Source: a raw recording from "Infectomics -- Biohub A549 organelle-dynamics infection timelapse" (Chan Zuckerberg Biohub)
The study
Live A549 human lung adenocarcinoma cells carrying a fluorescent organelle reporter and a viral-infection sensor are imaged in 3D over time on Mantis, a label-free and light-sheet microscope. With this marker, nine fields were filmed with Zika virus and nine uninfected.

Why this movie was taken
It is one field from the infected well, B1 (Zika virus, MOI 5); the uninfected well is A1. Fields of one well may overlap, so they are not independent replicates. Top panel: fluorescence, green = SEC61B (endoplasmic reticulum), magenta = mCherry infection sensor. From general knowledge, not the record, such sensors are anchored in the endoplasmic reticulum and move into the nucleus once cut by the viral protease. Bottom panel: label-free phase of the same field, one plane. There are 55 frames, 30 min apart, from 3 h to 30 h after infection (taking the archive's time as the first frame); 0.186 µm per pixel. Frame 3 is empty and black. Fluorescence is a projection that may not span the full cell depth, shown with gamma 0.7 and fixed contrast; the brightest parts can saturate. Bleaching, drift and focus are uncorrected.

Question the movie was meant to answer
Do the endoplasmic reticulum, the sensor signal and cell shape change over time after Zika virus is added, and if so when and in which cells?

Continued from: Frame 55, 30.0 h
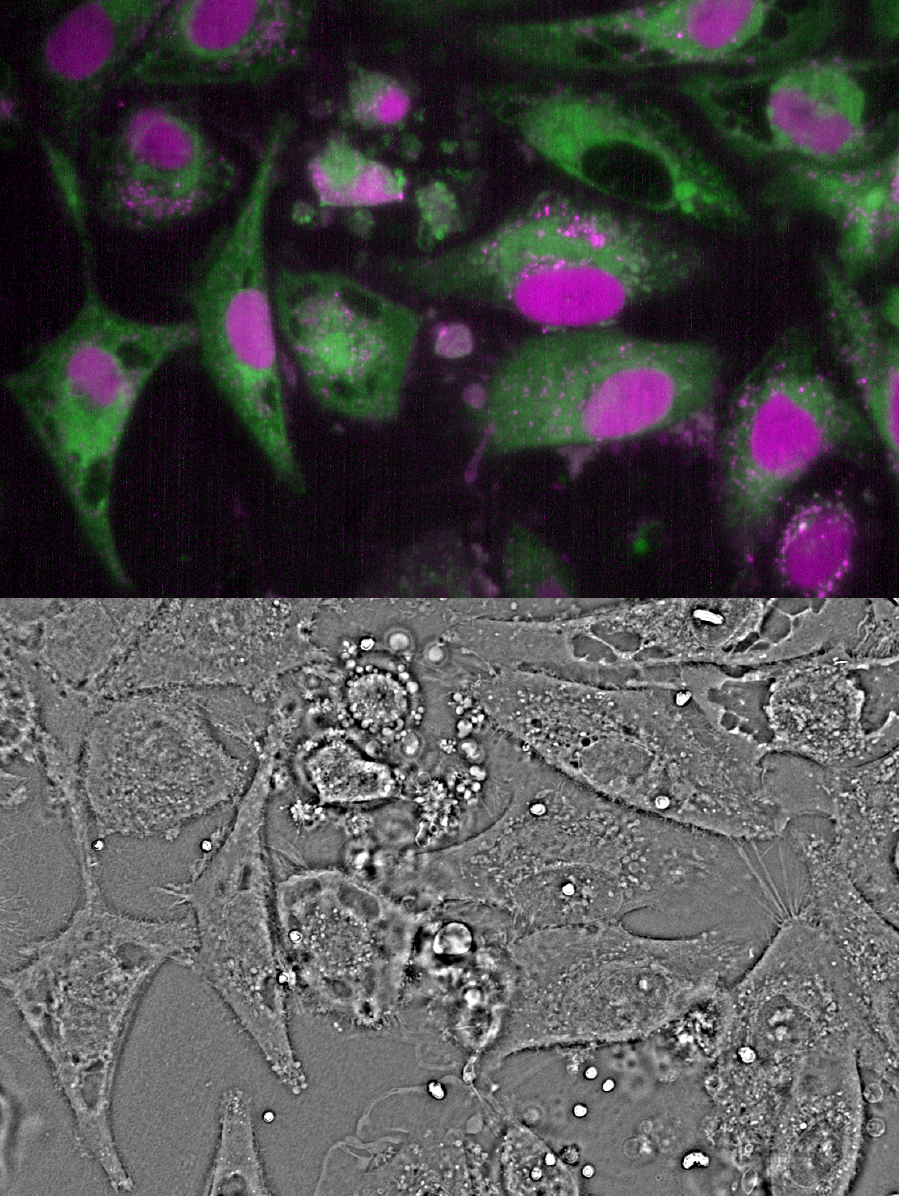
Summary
Zika makes its proteins at the ER, and its protease should free the mCherry sensor to enter nuclei. At 3 h SEC61B fills the cytoplasm, and the sensor is mostly diffuse there with some puncta; nuclei hold about half to three quarters of the cytoplasmic level. Until about 8 h the cells mainly crawl and reshape. From 9 h mCherry moves into nuclei, passing the cytoplasmic level at 9.5 h in the spindle cell, by 12.5 h in most cells and by about 13 h in the leaf-shaped cell and its upper neighbour. It reaches roughly four to six times that level by 30 h in intact cells.

ER gathers beside the nucleus of the leaf-shaped cell and its upper neighbour from 10.5 to 11 h, and lastingly notches the upper right nucleus by about 16 h. Vacuoles open in the upper right cell from about 17 h, in the upper neighbour by 20 h and in several more cells by 30 h. Cells die by blebbing from 17 h, and the vacuolated neighbour collapses at 28.5 h. Two cells divide, at about 21 and 24.5 h.

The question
Yes, in sequence. The sensor changes first and in nearly every cell that carries it, from 9 to 13 h; the cell with a dark nucleus, probably lacking the sensor, never changes. ER masses appear in only some cells from 10.5 h, vacuolation from 17 h, and death is scattered from 17 h. In three uninfected fields nuclei stay near half their cytoplasmic mCherry level from 3.5 to 30 h, no comparable vacuoles open, and cells keep dividing; a second infected field repeats the nuclear rise. So the sensor signal can be attributed to infection with good confidence, and its timing matches nuclear entry of another Zika protease reporter in A549 cells (PMC5850402). Vacuolation is probably viral. ER gathering is less specific, because at least one uninfected cell also crowds ER against an indented nucleus. Each condition is a single well, and fields may overlap. Dimming SEC61B, focus and shrinking nuclei affect exact values.

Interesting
1. ER-mass cells vacuolate. The leaf-shaped cell, its upper neighbour and the upper right cell develop SEC61B-free cavities, though other cells do too. Viral ER stress could swell ER lumen or endosomes. I am moderately confident of the association, less of the cause. Test with luminal ER and endosomal markers plus NS3 or double-stranded RNA staining, in both wells.

2. Sensor release and ER gathering are separable. The spindle and right-margin cells fill their nuclei earliest without a dense ER mass, while the leaf-shaped cell and its upper neighbour gather ER early but fill later. A mass can also disperse at mitosis (24 h) and regather in a daughter by 25 h. Protease activity may not need a large factory, or some masses may be centrosomal ER. Confidence is moderate, from few cells. Test by staining NS3, double-stranded RNA and centrosomes in the filmed cells.

3. Death takes two forms. The spindle and slender cells bleb with bright nuclear mCherry but no ER mass; the vacuolated cell loses nuclear mCherry while SEC61B remains, suggesting membrane rupture. The deaths of followed cells came roughly 6 to 18 h after the nucleus overtook the cytoplasm; in the other reporter line over half of reporter-positive cells died within 16 h of nuclear entry (PMC5850402). Confidence is low to moderate, because few cells died. Test with live caspase-3 and membrane-impermeant dye reporters, with and without caspase inhibition.

